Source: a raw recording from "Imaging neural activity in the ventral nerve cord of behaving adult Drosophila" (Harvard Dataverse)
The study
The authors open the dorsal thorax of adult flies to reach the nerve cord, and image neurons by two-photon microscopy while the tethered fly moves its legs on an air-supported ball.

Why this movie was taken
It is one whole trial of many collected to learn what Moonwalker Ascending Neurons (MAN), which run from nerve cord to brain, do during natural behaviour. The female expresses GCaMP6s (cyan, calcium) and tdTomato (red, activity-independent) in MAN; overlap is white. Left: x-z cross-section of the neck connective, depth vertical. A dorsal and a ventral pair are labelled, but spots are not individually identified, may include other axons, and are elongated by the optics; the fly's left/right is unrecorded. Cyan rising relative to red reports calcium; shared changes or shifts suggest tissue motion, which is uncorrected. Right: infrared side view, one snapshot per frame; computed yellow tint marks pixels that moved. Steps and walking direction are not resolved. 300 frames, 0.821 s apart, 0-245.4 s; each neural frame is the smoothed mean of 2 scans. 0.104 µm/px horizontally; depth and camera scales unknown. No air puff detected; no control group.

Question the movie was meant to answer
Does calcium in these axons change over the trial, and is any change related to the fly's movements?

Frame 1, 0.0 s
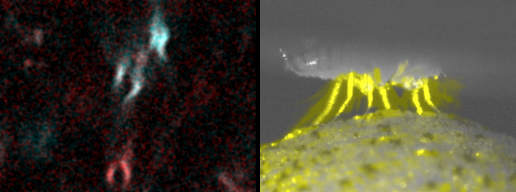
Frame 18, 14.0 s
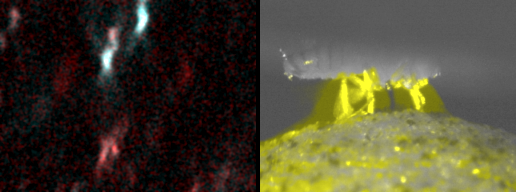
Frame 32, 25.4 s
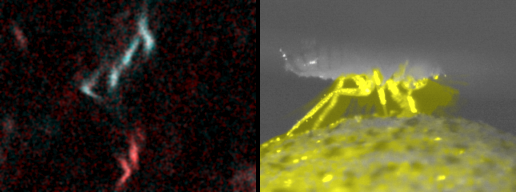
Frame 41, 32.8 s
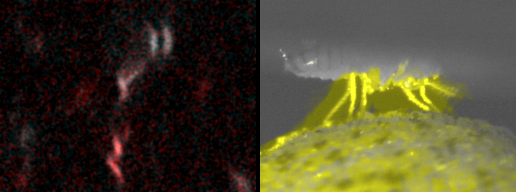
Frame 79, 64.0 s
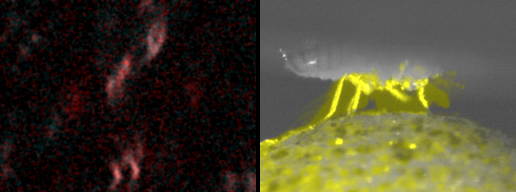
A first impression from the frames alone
Slow shared calcium bouts that start and stop while the legs never rest. Seen: GCaMP6s in the two upper profiles swings repeatedly against tdTomato, with rises over one to three seconds, falls over several seconds and bouts lasting from a few to tens of seconds, while the legs are tagged as moving almost throughout. At 168.3 and 183.8 s both profiles are single and similarly placed but have opposite label balance. Established: GCaMP6s decay limits how fast the falls can look, but cannot by itself hold a signal up for tens of seconds. Inference: these axons carry a state-like or rare-action signal rather than a general 'legs are moving' signal. The file cannot say which state or action.

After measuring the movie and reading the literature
Paired fly axons switch on and off mid-walk
A matched pair of axons running from a fly's nerve cord to its brain turned on and off together while the legs kept moving, and in this film 7 of 8 switch-ons came with a brief drop in leg movement, which fits the leg-pushing signal already reported for these cells but does not prove it.

What needs saying first: pushing force, leg pose and ball rotation cannot be measured here, there is no calcium-insensitive control, and the link between calcium and leg plants holds in two of four flies. The cause of the bouts is therefore untested.

The observation itself holds. In the two upper profiles the calcium ratio swings about five-fold and the two move together (r=0.94), while the red reference stays nearly flat and the lower profile follows only weakly. Neither clipping nor averaging two scans could create a green-only change. Eleven bouts last 1.6 to 41 s; decay constants of 2 to 4 s mean that the longer ones need renewed drive. The legs move in nearly every frame, although the ball almost stops around 208 s, with calcium high.

Shared bouts appear in all three other films, one per fly. Those flies do rest, mostly with low calcium, but 37 to 53% of their steadily moving frames are low too. So movement alone is not enough in any of the four flies. That part of the first reader's interpretation is supported.

The film allows one step further. In this trial calcium is unrelated to the amount of movement but lower when leg sweep is regular. Seven of eight rises fall within one frame of a brief drop in leg sweep, against 3.5 expected by shifting the record (p=0.021); fly4 gives 8 of 10 against 4.5 (p=0.032), but fly5 gives 6 of 10 against 5.2 and fly1 4 of 6 against 2.9, neither more than chance. Calcium drive away from drops, within bouts, is almost as high as near them. These tests were chosen after viewing and not corrected.

This is close to print. The source paper ties events in the dorsal pair to six-leg pushdowns and reports r=0.96 between sides. A later screen by the same laboratory found MANs encode pushing and backward walking more than forward walking, and that pushing often co-occurs with forward walking. That the upper profiles are the dorsal pair is inferred from position and coupling. What remains, as far as I read, is that the bouts last up to tens of seconds and fall silent in regular stepping in this one trial. They may be trains of pushes that snapshots every 0.82 s miss, or a held state; ball rotation from the archive would help to decide. I put repeated pushing or bracing at about 60%. This is an ordinary, clear example of a known signal.

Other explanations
1. Sustained behavioural or internal state that outlasts the starting action (about 20%). For: drive away from drops (0.176) is about what the plateau needs (0.172). Against: one snapshot per 0.82 s misses brief pushes, so repeated pushes would look the same.
2. General movement or arousal (about 10%). For: in fly1 calcium follows leg and ball motion (r=0.27-0.31); rest frames are mostly low in the other three flies (74%, 83%, 63%). Against: near floor during active stepping in the main film, and low in 37-53% of steadily moving frames elsewhere.
3. Motion, focus or clipping (under 3%). For: depth-shift covariance and no GFP control. Against: red nearly flat, lower profile does not follow, unclipped ratio agrees.
4. Slow indicator decay alone (about 1%). Against: 2-4 s constants cannot hold 20-41 s.
5. Backward walking or turning (the remainder): untestable, direction unresolved; a published MAN correlate.
Air puffs: none here; no mean effect in fly5 (-0.006, null SD 0.062).

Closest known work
PMC6197219 (opened, source): nearest. Same neurons and data, same left-right coupling, pushdown link. Left over: bout durations and low calcium during regular stepping, not described in the passages read.
PMC10076225 (opened, passages): MANs encode pushing and backward walking more, forward walking less; pushing often co-occurs with forward walking. It nearly predicts this film. Differs: mean activity per behaviour, no bout durations in the passages read.
PMC11446846 (opened, passages): brake ascending neurons halt walking; similar idea, different neurons.
PMC9411199 (opened, passages): pan-neuronal connective imaging, nothing on MANs found. PMC12222017 (opened, one passage): moonwalker descending neurons only.
Bidaye et al. 2014 (not opened, as cited in the source): MAN co-activation gives more sustained backward walking, perhaps by arresting forward walking.

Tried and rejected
Mean ball tint, blur, anisotropy, ball edge height, and leg, foreleg, hindleg, abdomen and head tint: no predictor consistent across flies; visible leg pixels gave r=0.18 (p=0.007) in the main film, not in fly5 or fly4. Calcium low when the ball spins fast: blur r=0.01. Leg-motion regularity as a general rule: fly1 opposite, fly5 not significant, fly4 weakly positive (r=0.26-0.30). Onset averages with a stricter definition (6 onsets) showed no clear drop in the main film (leg tint 0.76 against 0.80, null SD 0.03); the per-onset count was then run. Air puffs in fly5: no mean effect. Extra searches found no separate study of MAN persistence.

